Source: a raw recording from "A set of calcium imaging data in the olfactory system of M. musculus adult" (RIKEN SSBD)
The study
In vivo two-photon GCaMP imaging (Olympus FV1000) at several levels of the adult mouse olfactory system, from sensory neurons to mitral/tufted cells. The collection compares activity during nasal airflow (natural breathing, artificial sniffing or continuous flow) and during odors at several dilutions.

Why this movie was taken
It is trial 2 at airflow rate 300 (probably mL/min) in field anterior3 of the olfactory bulb, one of repeated trials at rates including 50, 100, 200 and 300. GCaMP (variant not recorded) reports calcium in olfactory sensory neuron axon terminals in glomeruli. Both panels show the same 509 x 509 µm field, 1.99 µm per pixel. Left: fluorescence in gray, fixed contrast, lightly smoothed. Right: dF/F against the mean of 0-9 s, with 4 µm blur; black no change, red +12%, yellow +32%, white +60% or more, blue -10%, cyan -20%. Frames are 0.429 s apart (3-frame running mean), 0.0 to 44.2 s. Stimulus times are not recorded; onset near 13 s is only inferred from sampled trials of the series, and the end is unknown. Motion and bleaching are uncorrected. Single sniffs cannot be resolved; fast flicker or banding may be aliasing.

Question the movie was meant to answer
Does calcium in these axon terminals change with nasal airflow at this rate and, if so, where and when?

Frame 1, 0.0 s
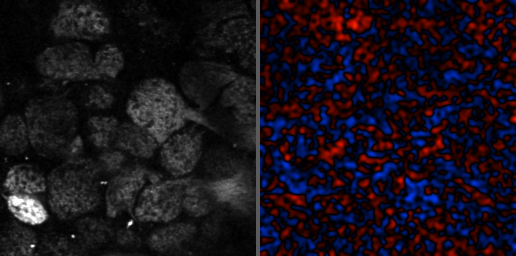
Axons of olfactory sensory neurons end here in glomeruli, the rounded neuropil islands of the olfactory bulb, many 60-120 µm across. From other work, each glomerulus gathers axons of neurons expressing one odorant receptor, which release glutamate onto mitral, tufted and periglomerular dendrites. GCaMP reports calcium in the terminals, so the dark mottling within glomeruli is probably unlabelled dendrites, and the dark gaps hold unlabelled juxtaglomerular cells and vessels. A tapering axon bundle joins the large central glomerulus, and a diffuse streak near the lateral edge of the field is probably another fascicle.

Many sensory neurons respond to pressure as well as odor, apparently through the same cAMP cascade, so airflow alone can make them fire and open calcium channels in their terminals. The experiment asks which glomeruli respond to flow at this rate.

The terminals are now at baseline. Resting brightness differs greatly between glomeruli, most strikingly in one small, intense glomerulus, but this may reflect GCaMP expression or axon density as much as resting calcium. The dF/F map is mostly fine noise around zero. The uppermost glomerulus sits slightly above its baseline mean and one in the lower group slightly below, perhaps from breathing-linked or spontaneous input, but one frame cannot separate this from noise.

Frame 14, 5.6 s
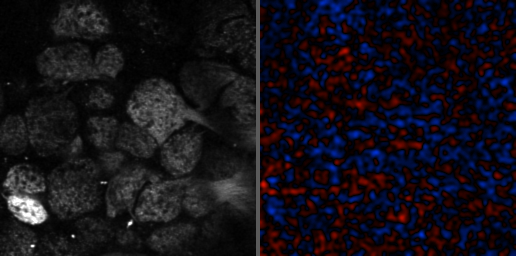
The sensory axon terminals stay at rest. No glomerulus holds a calcium rise over these 5.6 s, and deviations in dF/F remain within roughly 10% and change place from frame to frame instead of filling whole glomeruli. The uppermost glomerulus, slightly above its mean at the start, is slightly below it by 3.9 s and again now, and the low patch in the lower group has not persisted, so neither was a sustained response. Small breathing-linked inputs could hide in such fluctuations, but horizontal banding that crosses glomerular borders points to aliasing or motion.

The field as a whole leans a little above baseline at 0.9-1.7 s and a little below by 3.9 s. Because this slow sag ignores glomerular boundaries, bleaching or slight focus drift explains it better than a coordinated fall in calcium. The bright small glomerulus stays equally bright without a transient, consistent with high expression or dense axons, though steady high calcium is not excluded.

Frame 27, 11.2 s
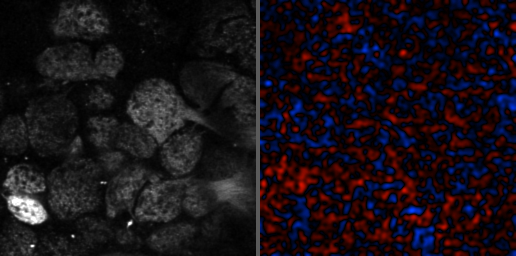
The sensory axon terminals are still at baseline, with no clear calcium response by 11.2 s. Most deviations stay within about 10% and reverse between sampled frames. At 8.6 s the uppermost glomerulus dips, as does a horizontal strip across the intense small glomerulus and its large dim neighbour, and both dips are gone by 9.4 s. Loss of calcium confined to a strip that crosses glomeruli is implausible, so motion or breathing aliased by the scan fits better.

Two weak deviations last longer. The upper partner of the intense small glomerulus lies slightly above baseline from 8.6 to 11.2 s, and part of a glomerulus at the lower edge lies mostly below it from 9.4 s. The first could be weak spontaneous or breathing-driven input to one receptor type, but it spreads past the glomerular border, and slight tissue shift could produce both. They precede the inferred airflow onset, so they set the noise level that a real response must exceed.

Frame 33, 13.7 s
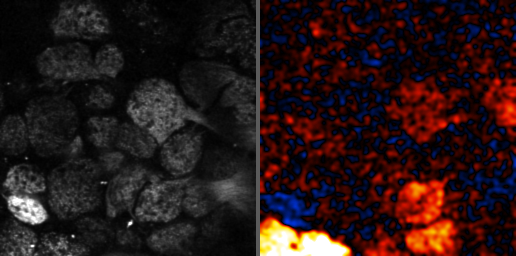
Sensory neurons of some receptor types have begun to drive calcium into their terminals, the first clear response and close to the inferred airflow onset. Two dim glomeruli at the lower edge, beneath the intense small one, rise first, from baseline at 12.9 s to well above noise at 13.3 s and about 50-60% by 13.7 s. Two neighbours farther along the lower group then reach roughly 12-18%, with weaker rises of about 5-11% in the large central glomerulus and the one at the lateral edge. These rises fill glomeruli and stop near their borders, which motion or bleaching would not produce.

The upper glomeruli and several large dim ones barely change, so recruitment is selective at first, probably reflecting receptor-specific pressure sensitivity, though odor traces in the air could contribute. The lead may reflect lower threshold or faster input, but frame averaging and scan timing blur latency.

The intense glomerulus dips by only about 4%, little beyond its earlier fluctuations. Loss of tonic input could begin this way, but the change is still too small to interpret.

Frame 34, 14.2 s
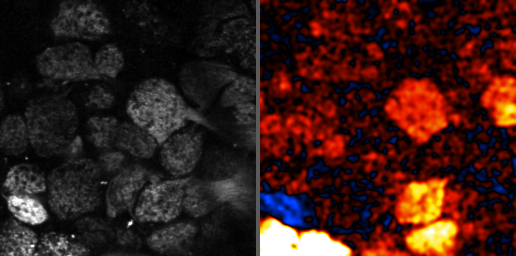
The responding axon terminals keep accumulating calcium, and the response now deepens in glomeruli already recruited while fainter ones start. The two leading glomeruli exceed the 60% ceiling of the dF/F map, but raw fluorescence is not capped and still climbs steeply in both, its rise above rest having grown by two-thirds or more since 13.7 s. Their two neighbours in the lower group reach about 25 and 40%, the lateral-edge glomerulus about 17-27%, and the large central one about 13%, filled almost to its border. Continued spiking probably adds calcium faster than terminals clear it, though the three-frame averaging would also stretch an abrupt step over about a second.

Selectivity holds: the glomerulus just below the central one stays near baseline beside strong responders. A small neighbour lateral to the lower group rises weakly, and the small wedge on the lower flank of the large dim glomerulus above the intense pair reaches about 10%.

The intense glomerulus falls further, to about 8% below baseline, across its whole area rather than with the paired edges of a sideways shift. Reduced tonic input or presynaptic inhibition from periglomerular cells is possible, but a focus shift remains open.

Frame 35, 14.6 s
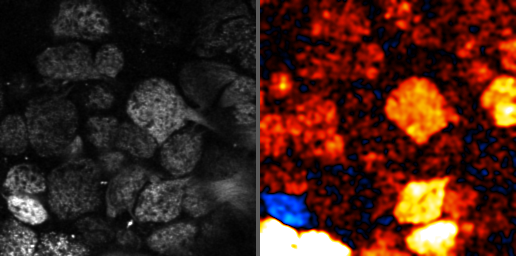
More receptor types now contribute as late, weak responders join the strong ones. The large dim glomerulus above the intense pair and its neighbour at the field edge rise from about 6% to roughly 9-12%, ending fairly sharply where the large one's border lies, and the small wedge-shaped glomerulus on its lower flank reaches about 17%. The uppermost glomerulus, dim speckled glomeruli along the upper border of the field and a small one at the lateral edge start to rise too, to about 5-14%. Their sensory neurons probably have a higher threshold or receive weaker flow-driven input.

Calcium is still building in the earlier responders: the large central glomerulus goes from about 13% to about 22%, and the two lower-group glomeruli to about 36% and 52%. Entry therefore still outpaces clearance, although frame averaging smooths the timing.

The glomerulus below the central one and the large dim one beside the intense pair stay near baseline, so recruitment remains selective. The intense glomerulus is now slightly more than 10% down, matching its outline closely, which favours a glomerulus-specific fall without excluding local focus shift.

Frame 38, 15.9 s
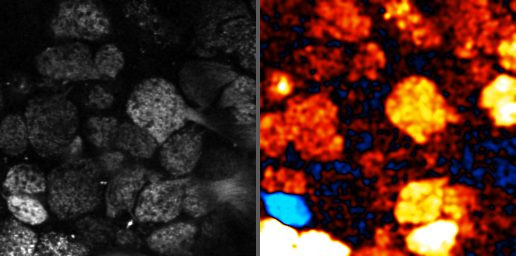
Recruitment broadens and the responding glomeruli diverge in time. Calcium still builds in the large central glomerulus, to about 28%, and in the lateral-edge one, to about 45-55%. The nearer of the two strong lower-group glomeruli instead peaks near 15.0 s and slips to about 34%, so clearance there now exceeds entry. Raw fluorescence shows the two leaders cresting at about 14.6 and 15.4 s and just starting to ease, although the dF/F map is capped. Adaptation of the sensory neurons is a likely cause, with presynaptic inhibition of their terminals possible.

Higher-threshold receptor types keep joining. The small glomerulus at the upper lateral edge reaches about 30%, the speckled group along the upper border about 12-17%, and the uppermost glomerulus about 12%. A very dim small glomerulus above the large dim pair climbs to about 30% and becomes visible in raw fluorescence. The glomerulus below the central one stays near baseline.

The intense glomerulus falls steadily to nearly 20% below baseline while its upper partner rises to about 11%. These opposite signs, with virtually no tissue displacement, favour reduced tonic input or presynaptic inhibition; its internal mottle stays crisp, which argues against defocus.

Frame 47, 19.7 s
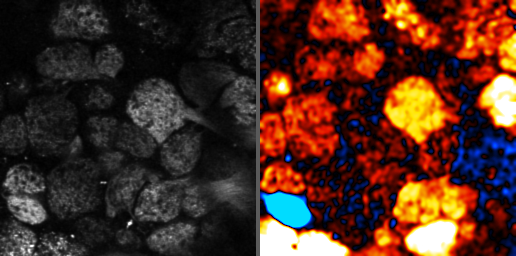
The terminals have moved from onset to a sustained, uneven plateau, with calcium entry and clearance nearly balanced in some glomeruli and clearance winning in others. The large central glomerulus holds near 30%. The lateral-edge glomerulus and the farther strong lower-group one still build, and the small lateral neighbour in the lower group reaches about 30%, matching the glomerulus beside it. Both leaders stay near the map's 60% ceiling, but in raw fluorescence one has lost about 20% and the other about 30% of its peak rise. The large dim glomerulus also eases, and the small wedge on its flank drops from about 18% to below 10% by 18.4 s. Such declines fit adaptation; after prolonged odor, mouse glomeruli lose input mainly because the sensory neurons adapt, with release still intact [PMC4585128]. Presynaptic inhibition remains possible.

The intense glomerulus passes the map's -20% limit by about 16.3 s, and raw fluorescence shows it nearly 40% down by 18.9 s. Its mottle stays crisp while nearby glomeruli brighten, so lost tonic input or presynaptic inhibition explains the fall far better than defocus.

The diffuse fall around the lateral fascicle ignores glomerular borders, so blood-volume absorption or focus drift is likelier than axonal inhibition.

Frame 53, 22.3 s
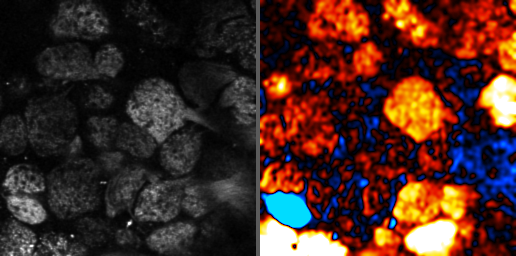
Sensory drive appears to continue, but calcium is slowly falling in many glomeruli, so clearance slightly exceeds entry there. The large dim glomerulus above the intense pair thins gradually to about 8%, the large central glomerulus slips from about 30% to 25%, and the nearer strong lower-group one eases to about 24%. Raw fluorescence reveals the same in the leaders, capped in the dF/F map: they have lost about a third and more than 40% of their peak rise. The sensory neurons probably adapt, although presynaptic inhibition could help. Gaps between glomeruli also drift slightly below baseline, so focus drift or bleaching may add a little.

The decline is receptor-specific. The uppermost glomerulus holds near 15%, the farther strong lower-group one is still at its peak near 21 s, and the small lateral neighbour, at about 30-33%, now exceeds the glomerulus beside it. With no abrupt, shared collapse, nothing here marks the end of airflow.

The intense glomerulus stays below the map's -20% limit. Its raw fluorescence has levelled off about 40% down, so whatever suppresses these terminals is maintained and close to steady.

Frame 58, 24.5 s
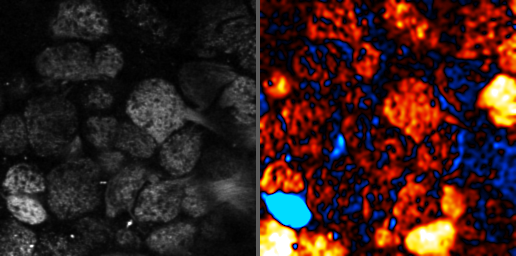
Calcium clearance now clearly outpaces entry in most responding terminals, so sensory drive has probably dropped sharply, perhaps because airflow stopped near 23.6-24 s. The large central glomerulus holds near 27% until 23.6 s, then falls to about 13% by 24.5 s. The nearer strong lower-group glomerulus, already easing since 15 s, drops to roughly 8%. The farther strong one, the lateral-edge glomerulus and both leaders fall below the 60% ceiling, one leader to about 25%. This near-synchronous fall within glomerular borders is too fast for bleaching, and unlike the earlier adaptation it is shared; other trials at this rate collapse at the same time, as expected if the stimulus ends here. Calcium pumps probably drive it, with GCaMP unbinding and frame averaging slowing its appearance.

The intense glomerulus is still below the map's -20% limit, but raw fluorescence has begun to turn, from about 40% down at 23.2 s to about 35% down. Suppression thus starts to lift as the excited terminals lose their drive, linking both to the same flow.

The small wedge on the flank of the large dim glomerulus, an early responder that adapted quickly, sinks about 10% below baseline. After-suppression is possible, but tissue drift of about 1 µm contributes at its edge.

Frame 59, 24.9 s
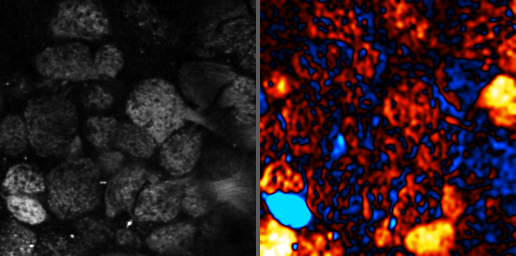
Calcium clearance continues across the responding terminals, supporting a real drop in sensory drive. The large central glomerulus slips from about 13% to about 6%, the nearer strong lower-group glomerulus breaks up toward baseline, and the farther strong one falls to roughly 30%. The uppermost glomerulus also thins toward noise. Pumps and exchangers are probably removing calcium faster than residual spiking admits it, although frame averaging still carries part of the earlier response forward.

The glomeruli remain unequal. One leader stays largely above 40% while its partner is patchy near 12%. The lateral-edge glomerulus splits: its upper lobe holds around 30-50%, but its lower lobe drops to about 15-25%. These lobes may be adjacent glomeruli served by different receptor types, or parts of one with unequal input.

The intense glomerulus remains beyond the map's -20% limit, yet its raw fluorescence edges up again, to about one-third below baseline. Its terminals are therefore regaining calcium slowly while the others lose it, as expected if tonic input returns when flow-driven suppression ends.

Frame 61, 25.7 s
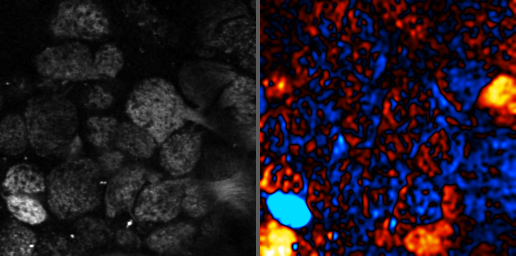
Calcium is now nearly back to resting levels in the weaker and faster-decaying terminals, while the strongest responders still hold a residue. The large central glomerulus drops from about 6% to almost baseline. The farther strong lower-group glomerulus falls to about 14%, and the lateral-edge upper lobe to roughly 20-40%. One leader still sits around 25-45%. These tails probably reflect larger calcium loads, slower extrusion or residual firing.

The nearer strong lower-group glomerulus, which adapted early, now dips about 4% below baseline, while its small lateral neighbour stays near 6%. After-suppression or lost breathing-driven input could cause this undershoot. However, gaps between glomeruli and the lateral fascicle region also sink by a similar amount, so focus drift or blood-volume change may account for it.

The intense glomerulus is still beyond the map's -20% limit, but raw fluorescence has recovered from about 40% to 28% below baseline in the 2 s since the collapse began. This smooth, flow-linked return, about ten times larger than the drift elsewhere, fits gradual release from suppression much better than persistent defocus.

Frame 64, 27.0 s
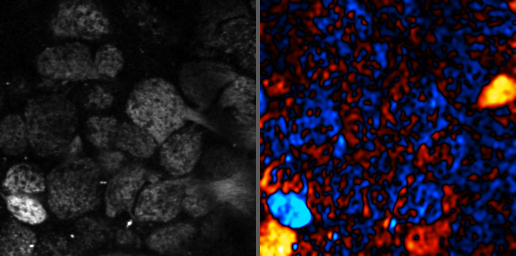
The intense glomerulus recovers quickly while calcium drains slowly from the last strongly loaded terminals. Its raw fluorescence, about 28% down at 25.7 s, is only about 16% down at 27.0 s, and breaks in the map's -20% cap appear from 26.2 s. More than half of the fall has thus been reversed within about 3 s of the shared collapse, supporting flow-linked suppression with slow release; the kinetics could reflect returning tonic spiking together with slow GCaMP responses.

Clearance now differs sharply between neighbours. The lateral-edge lower lobe falls to near baseline, while the upper lobe holds roughly 25-40% with a crisp border, favouring two glomeruli with different input or extrusion rates. Since 25.7 s the upper lobe has not fallen at all, which extrusion alone would not produce. One leader stays near 25-40%, still easing, while the farther strong lower-group glomerulus falls to about 7%.

The nearer strong one remains about 4% below baseline, and the large dim glomerulus above the intense pair, which also declined early, dips to about 3% below. Both are weak, and the fascicle region is slightly low too, so a true undershoot stays uncertain.

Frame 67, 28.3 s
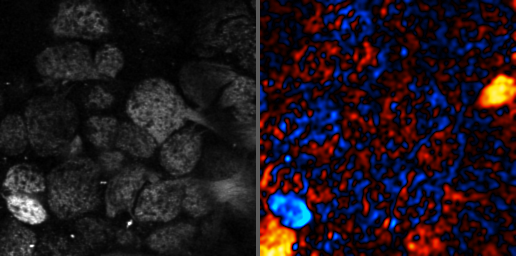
The weaker axon terminals settle toward resting calcium while a few strongly loaded ones differ in how they clear. The remaining leader eases to about 26%, and the farther strong lower-group glomerulus thins to about 5%. The lateral-edge upper lobe barely moves, at roughly 25-40%, and has been level since 25.7 s. A level signal beside a steadily falling leader suggests that residual firing, rather than slow extrusion alone, sustains the lobe.

The intense glomerulus keeps recovering to about 11-13% below baseline, with the deepest fall confined mainly to its lower lateral margin. Gradual release from suppression fits. The nearer strong lower-group glomerulus also rises from about 4% below baseline to near zero, and the large central one and the fascicle region lift by a few percent. Refocusing or blood-volume change could explain that small common lift, but not the much larger return of the intense glomerulus.

Paired rises and falls at a bright speck and along glomerular edges reveal slight tissue displacement, so the weak signal below the central glomerulus is not clearly neural.

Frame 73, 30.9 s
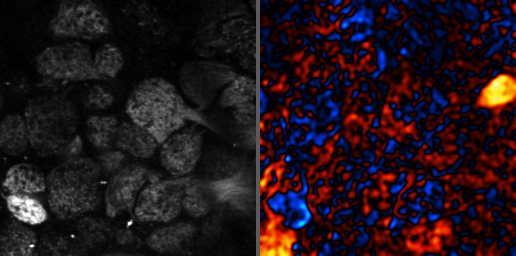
Most axon terminals stay near resting calcium, while the two slowest now behave differently. The remaining leader keeps clearing smoothly, from about 26% to 19%, as slow extrusion or gradually fading drive would produce. The lateral-edge upper lobe instead holds near 30%, with no net fall since about 25.7 s. Extrusion alone should keep lowering this signal, so residual firing of its sensory neurons, perhaps driven by breathing, now seems likelier than slow pumping; a lasting focus shift confined to this lobe is a weaker alternative. The farther strong lower-group glomerulus stays near 8%.

The intense glomerulus has almost recovered, to about 4% below baseline across its interior, so its tonic calcium returns within about 7 s of the shared collapse. The remaining deficit narrows to a rim at its lower lateral margin, which tissue displacement of less than a micrometre would produce.

The fascicle region and the gap beside it lift slightly above baseline across glomerular borders, fitting refocusing or blood-volume change. The nearer strong lower-group glomerulus fluctuates around zero, so its earlier dip has gone.

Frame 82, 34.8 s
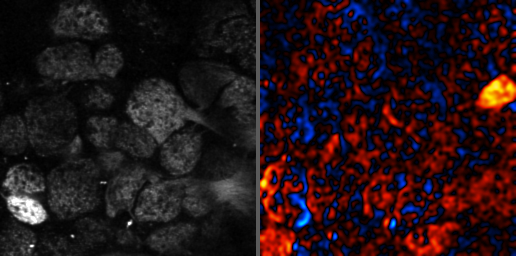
The slowest-clearing axon terminals both lose calcium in this interval, but along different courses. The remaining leader declines smoothly from about 19% to 11%, continuing its slow clearance. The lateral-edge upper lobe stays near 30% until 33.5 s and then steps down to about 22%. A level signal lasting about 8 s and then giving way suits residual firing that weakens more than extrusion alone, although one trial and the noise limit that reading. The farther strong lower-group glomerulus stays near 7%, while most others remain near rest.

The intense glomerulus completes its return, from about 4% below baseline to near zero across its interior. What remains is a lateral rim of loss opposite a raised medial rim, a pattern of sideways tissue shift shared by the bright speck and the central glomerulus's raised medial edge. This remnant is mainly displacement, whereas the earlier fall filled the whole glomerulus before the tissue had moved appreciably and so is better explained by suppression.

The nearer strong lower-group glomerulus stays around zero. The fascicle region's slight rise still crosses borders, favouring focus or blood-volume change.

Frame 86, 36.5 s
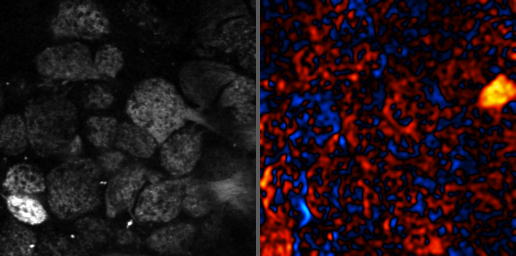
Most axon terminals stay near resting calcium, and the two slowest remain apart. The lateral-edge upper lobe holds at roughly 20-30% with its border still crisp, while the remaining leader eases slightly to about 9%. Residual spiking of the lobe's sensory neurons, or very slow extrusion, could sustain it; 1.7 s is too short to choose. The farther strong lower-group glomerulus is down to about 5%.

The slight rise around the lateral fascicle fades from 35.6 s. It crosses glomerular borders, so focus drift or blood-volume change remains likelier than shared axonal activity. Parts of the large dim glomerulus above the intense pair sink locally, but its average is only 1-3% below baseline, too weak to call an undershoot.

The intense glomerulus keeps a near-zero interior and a lowered lateral rim opposite a raised medial one, so its recovery is finished and displacement explains what remains.

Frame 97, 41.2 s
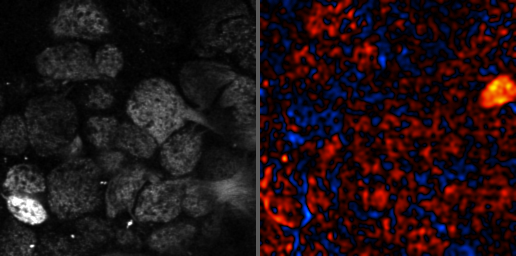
The sensory axon terminals are almost all back at resting calcium, and one glomerulus, the lateral-edge upper lobe, carries most of the remaining response. It stays near 24% until about 40.3 s and then eases to about 19% by 41.2 s, some 17 s after the collapse began. The remaining leader fades from about 9% to 4%, now hard to separate from noise. After its loss near 34 s the lobe has again been level for several seconds, which favours weak continued firing of its sensory neurons over slow extrusion alone, although a focus change that brightens it is not excluded.

The large dim glomerulus above the intense pair lies slightly below baseline, by only about 1-3% on average, with the dip filling more of it around 39.5-40.3 s. A small lasting undershoot is possible, but bleaching or tissue shift could produce so little. The small wedge on its flank is raised by about 6%, so the two do not move together.

The intense glomerulus keeps opposite raised and lowered rims, so displacement there persists.

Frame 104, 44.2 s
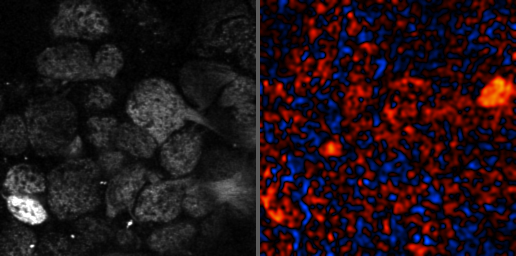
The sensory axon terminals end the recording mostly at resting calcium, and the last strong residue continues to decline. The lateral-edge upper lobe eases from about 19% to 17%, some 20 s after the collapse began, so its drive is probably still fading. The remaining leader is no longer separable from noise.

One small change is new: the medial lower part of the wedge on the flank of the large dim glomerulus climbs from about 7% at 42.9 s to roughly 20% by 44.2 s, and brightens in raw fluorescence. Spontaneous or breathing-driven input to these axons could raise their calcium; they had responded early to the airflow and adapted fast, so they are clearly excitable. The rise is confined to a few frames and a small area, however, so a slight focus shift at this structure is as likely. The large dim glomerulus beside it returns to a mixed signal around zero, leaving no undershoot at the end.

The intense glomerulus keeps its displacement rims.

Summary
Olfactory sensory neurons send axons to glomeruli, each known to collect neurons expressing one odorant receptor. Firing opens calcium channels in the terminals, which GCaMP reports and which drives glutamate release onto bulb neurons. The terminals stayed near rest until 12.9 s. Two dim lower-edge glomeruli rose from 13.3 s, reaching about 50-60% by 13.7 s. Others in the lower group, the large central glomerulus and the lateral-edge pair followed, and weaker ones, including several along the upper border, joined by 14.2-15.9 s. Both leaders and some others then sagged, probably through adaptation or presynaptic inhibition, while others kept building, and an uneven plateau lasted to about 23.6 s. Calcium then fell almost together, so drive probably dropped sharply. Most terminals neared rest by 25.7-28.3 s, but one leader kept a residue until about 41 s and the lateral-edge upper lobe was still about 17% up at 44.2 s. The intense glomerulus did the opposite: its raw fluorescence fell about 40%, began recovering near 24 s as the others collapsed, and was near baseline by 31-35 s.

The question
Yes, very probably: terminal calcium rises in selected glomeruli at 13.3-13.7 s, near the inferred onset, and falls together at 23.6-24.5 s. The strongest responses lie at the lower edge, in the lower group and at the lateral edge; the central glomerulus reaches about 30%, while the glomerulus just below it stays near baseline. The 14.6 s frame shows this map, 24.5 s the shared fall, and 30.9 s the uneven tails. Three other trials at this rate repeat the map and both times, so the change is locked to the trial and not spontaneous. In single trials at rates 50 and 100, most glomeruli rise at the same time but fade far more within a few seconds, so rate seems to govern how well the response is sustained. Stimulus times are unrecorded, single sniffs are unresolved, and trace odor carried by the air is not excluded. Other work also finds airflow responses in about half of glomeruli, with receptor-specific strength [PMC13116878].

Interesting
1. The brightest glomerulus dims by about 40% in raw fluorescence while its neighbours respond. Its mottle stays crisp, the fall precedes appreciable tissue drift, it repeats in all four trials at this rate, and it is smaller in the trials at 100 and 50 (about 25% and 20%). That makes defocus unlikely and a flow-linked fall in tonic calcium fairly certain. The cause is not: flow may lower the axons' drive, for example by clearing an ambient odor, or their terminals may be presynaptically inhibited, as D2 and GABA-B receptors can do [PMC7304284]. Test with odor-free air, nostril block and receptor blockers.

2. The lateral-edge lobes part after the collapse: the lower is near baseline by 27 s, while the upper stays level near 30% from 25.7 to 33.5 s. The split recurs in every trial at this rate. They may be two receptor types. A level tail fits lasting firing better than slow extrusion, with moderate confidence. Test by receptor labelling and by comparing decay after brief electrical stimulation of the axons.

3. Response shape differs by glomerulus. The leaders and the nearer lower-group glomerulus peak near 15 s and lose a third to a half of their rise by 23 s, while the farther one builds until about 21 s; the four trials agree. A small neighbour also builds and passes the nearer one by about 20 s. Receptor-specific adaptation or presynaptic inhibition could explain it. Test with longer flow steps, more rates and presynaptic blockers.

